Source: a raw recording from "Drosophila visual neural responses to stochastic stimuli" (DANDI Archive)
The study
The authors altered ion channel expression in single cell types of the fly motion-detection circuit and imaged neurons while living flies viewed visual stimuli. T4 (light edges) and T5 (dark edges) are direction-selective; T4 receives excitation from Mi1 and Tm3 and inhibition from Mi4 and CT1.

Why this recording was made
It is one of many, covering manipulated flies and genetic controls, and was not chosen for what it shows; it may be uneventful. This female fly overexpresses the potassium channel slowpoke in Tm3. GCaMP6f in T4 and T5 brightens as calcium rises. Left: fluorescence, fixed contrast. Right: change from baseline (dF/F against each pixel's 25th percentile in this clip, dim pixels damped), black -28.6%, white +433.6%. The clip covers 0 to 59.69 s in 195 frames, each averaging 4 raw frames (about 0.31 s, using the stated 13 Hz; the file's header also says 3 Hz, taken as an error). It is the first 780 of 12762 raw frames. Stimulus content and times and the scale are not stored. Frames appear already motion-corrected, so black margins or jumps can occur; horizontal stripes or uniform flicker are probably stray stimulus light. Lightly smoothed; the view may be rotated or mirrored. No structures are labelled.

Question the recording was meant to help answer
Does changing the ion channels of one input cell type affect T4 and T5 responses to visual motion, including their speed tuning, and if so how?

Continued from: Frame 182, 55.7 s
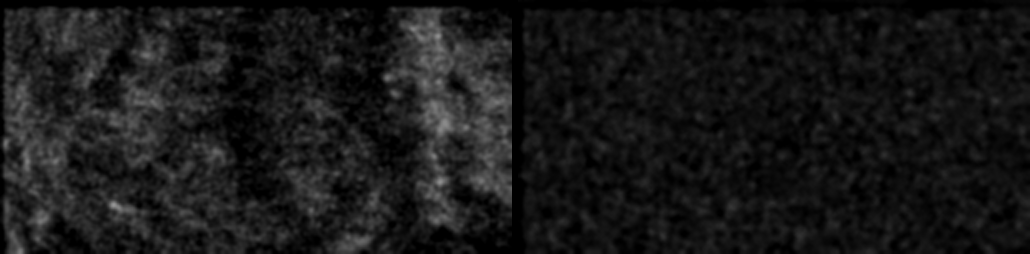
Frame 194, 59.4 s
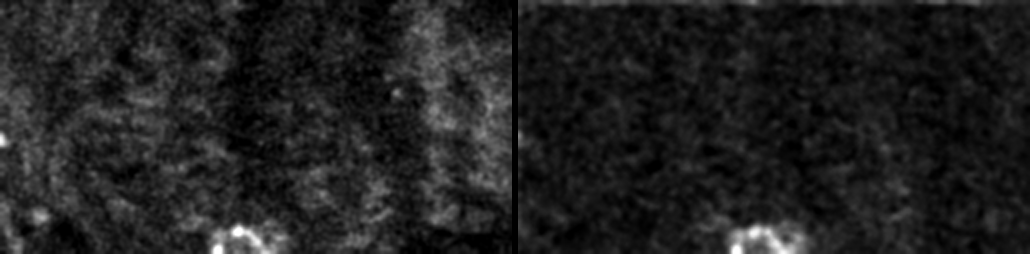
T4 or T5 neurons respond a fifth time just before the clip ends, and the response repeats the opening of the first. A weak patch near the brighter band appears at 58.2 s and lasts to 59.1 s, then at 59.4 s a ring of lobes, strongest in two spots, rises from baseline to strong dF/F at the limit of the imaged area. The same ring appeared at the same place 48.0 s earlier, at 11.4 s, again after activity near the brighter band. A frame shift accompanies it, but the puncta stay put, so strong calcium entry is likelier than tissue moving into view.

This match suggests a repeating cycle of four stimuli in 48 s, about 12 s each, with uneven onsets because each edge takes a different time to reach these cells. The background is rising again, so this is probably the light edge returning and T4 responding.

The dark core may again be unlabelled processes surrounded by terminals. Responses still recur strongly with slowpoke overexpressed in Tm3. Whether T4 speed tuning is altered needs stimulus records, several speeds and control flies.

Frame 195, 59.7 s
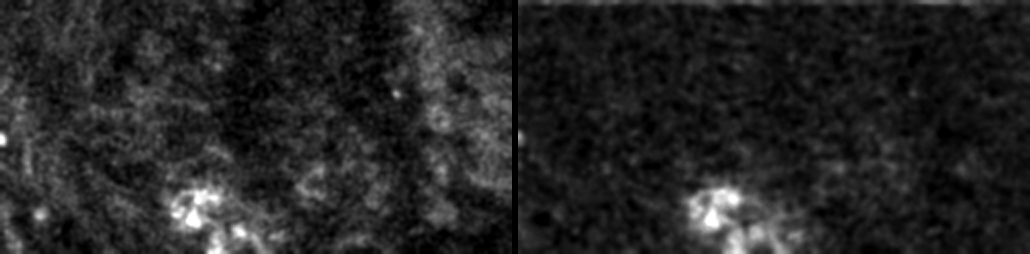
T4 or T5 neurons turn the fifth response into the start of a sweep as the clip ends, with calcium activity passing from the ring into the fibre-side neuropil. Within 0.3 s a neighbouring cluster nearer the margin fibres, only a faint haze at 59.4 s, rises to strong dF/F as lobes around a small dark core. The ring breaks into weaker spots and a short strand that still glow, probably through GCaMP6f decay or continuing activity. Puncta on both sides hold their positions, so a new group of terminals has been recruited rather than the ring displaced.

The step from ring to cluster is the one seen at 11.4 to 11.7 s, at the same sites and equally strong. The same cells therefore answer the repeated stimulus with little sign of fatigue.

Five strong responses in one minute show that slowpoke overexpression in Tm3 does not abolish this pathway's output. The rising background points to a light edge, so T4 itself is probably still responding, although its strength and speed tuning cannot be judged without stimulus records, several speeds and matched control flies.

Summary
T4 and T5 neurons detect local motion by combining excitation and inhibition from neighbouring points in the visual map. In this fly their calcium is low most of the time, interrupted by brief, ordered recruitment of neighbouring terminals, probably in the lobula plate. After a small rise in a branched neurite (9.5 to 11.1 s), four complete sweeps run at about 11.4 to 14.5, 23.1 to 25.8, 32.6 to 35.4 and 44.9 to 48.0 s. A fifth starts at 58.2 to 59.4 s and repeats the first 48.0 s later. The first, second and fifth follow one strip beside the margin fibres in one direction. The third and fourth run the opposite way in a neighbouring strip nearer the dark gap, and the fourth also fills the band beyond it. Lobes usually fall to half within about 0.3 to 0.6 s, and fixed puncta rule out tissue movement. The sweeps are visually driven: three other flies, one a control, show all five at nearly the same times. A uniform background, probably stray display light, rises with the first, third and fifth sweeps and falls with the second and fourth. These are therefore probably light edges driving T4 and dark edges driving T5.

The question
This movie does not answer the question. It shows that slowpoke overexpression in Tm3 does not abolish strong responses (33.8, 46.5 and 59.7 s). If the background marks the display, T4 still responds to light edges, while T5, whose main inputs are Tm1, Tm2, Tm4, Tm9 and CT1 [PMC12548851], responds to dark ones. Speed tuning cannot be read: all four sweeps cross the map at similar rates, within about 25%, so probably only one speed was shown. A shift in T4's preferred speed, a weaker response or no change would all fit. Several edge speeds, stimulus records and matched controls are needed.

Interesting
1. Opposite sweeps use neighbouring strips (13.2 and 25.2 s against 34.2 and 46.5 s). The strips are probably lobula plate layers 1 and 2, which prefer opposite horizontal directions [PMC5582866]. I am confident of the reversal and strips, less so of the layer names. Stimulus directions or a layer marker would test this.

2. Light edges recruit about 1.5, 1.6 and 0.9 times the area that dark edges do in three Tm3 slowpoke flies, but 3.2 times in the one control with a comparable view. Weakened Tm3 drive to T4 could do this, but so could imaging plane or driver background. Confidence is low; many flies with a Tm3 driver control would decide.

3. The band beyond the puncta never responds. Its round dark holes suggest cell bodies, where calcium signals may be small, rather than a differently tuned layer. Confidence is moderate; a nuclear label would settle it.

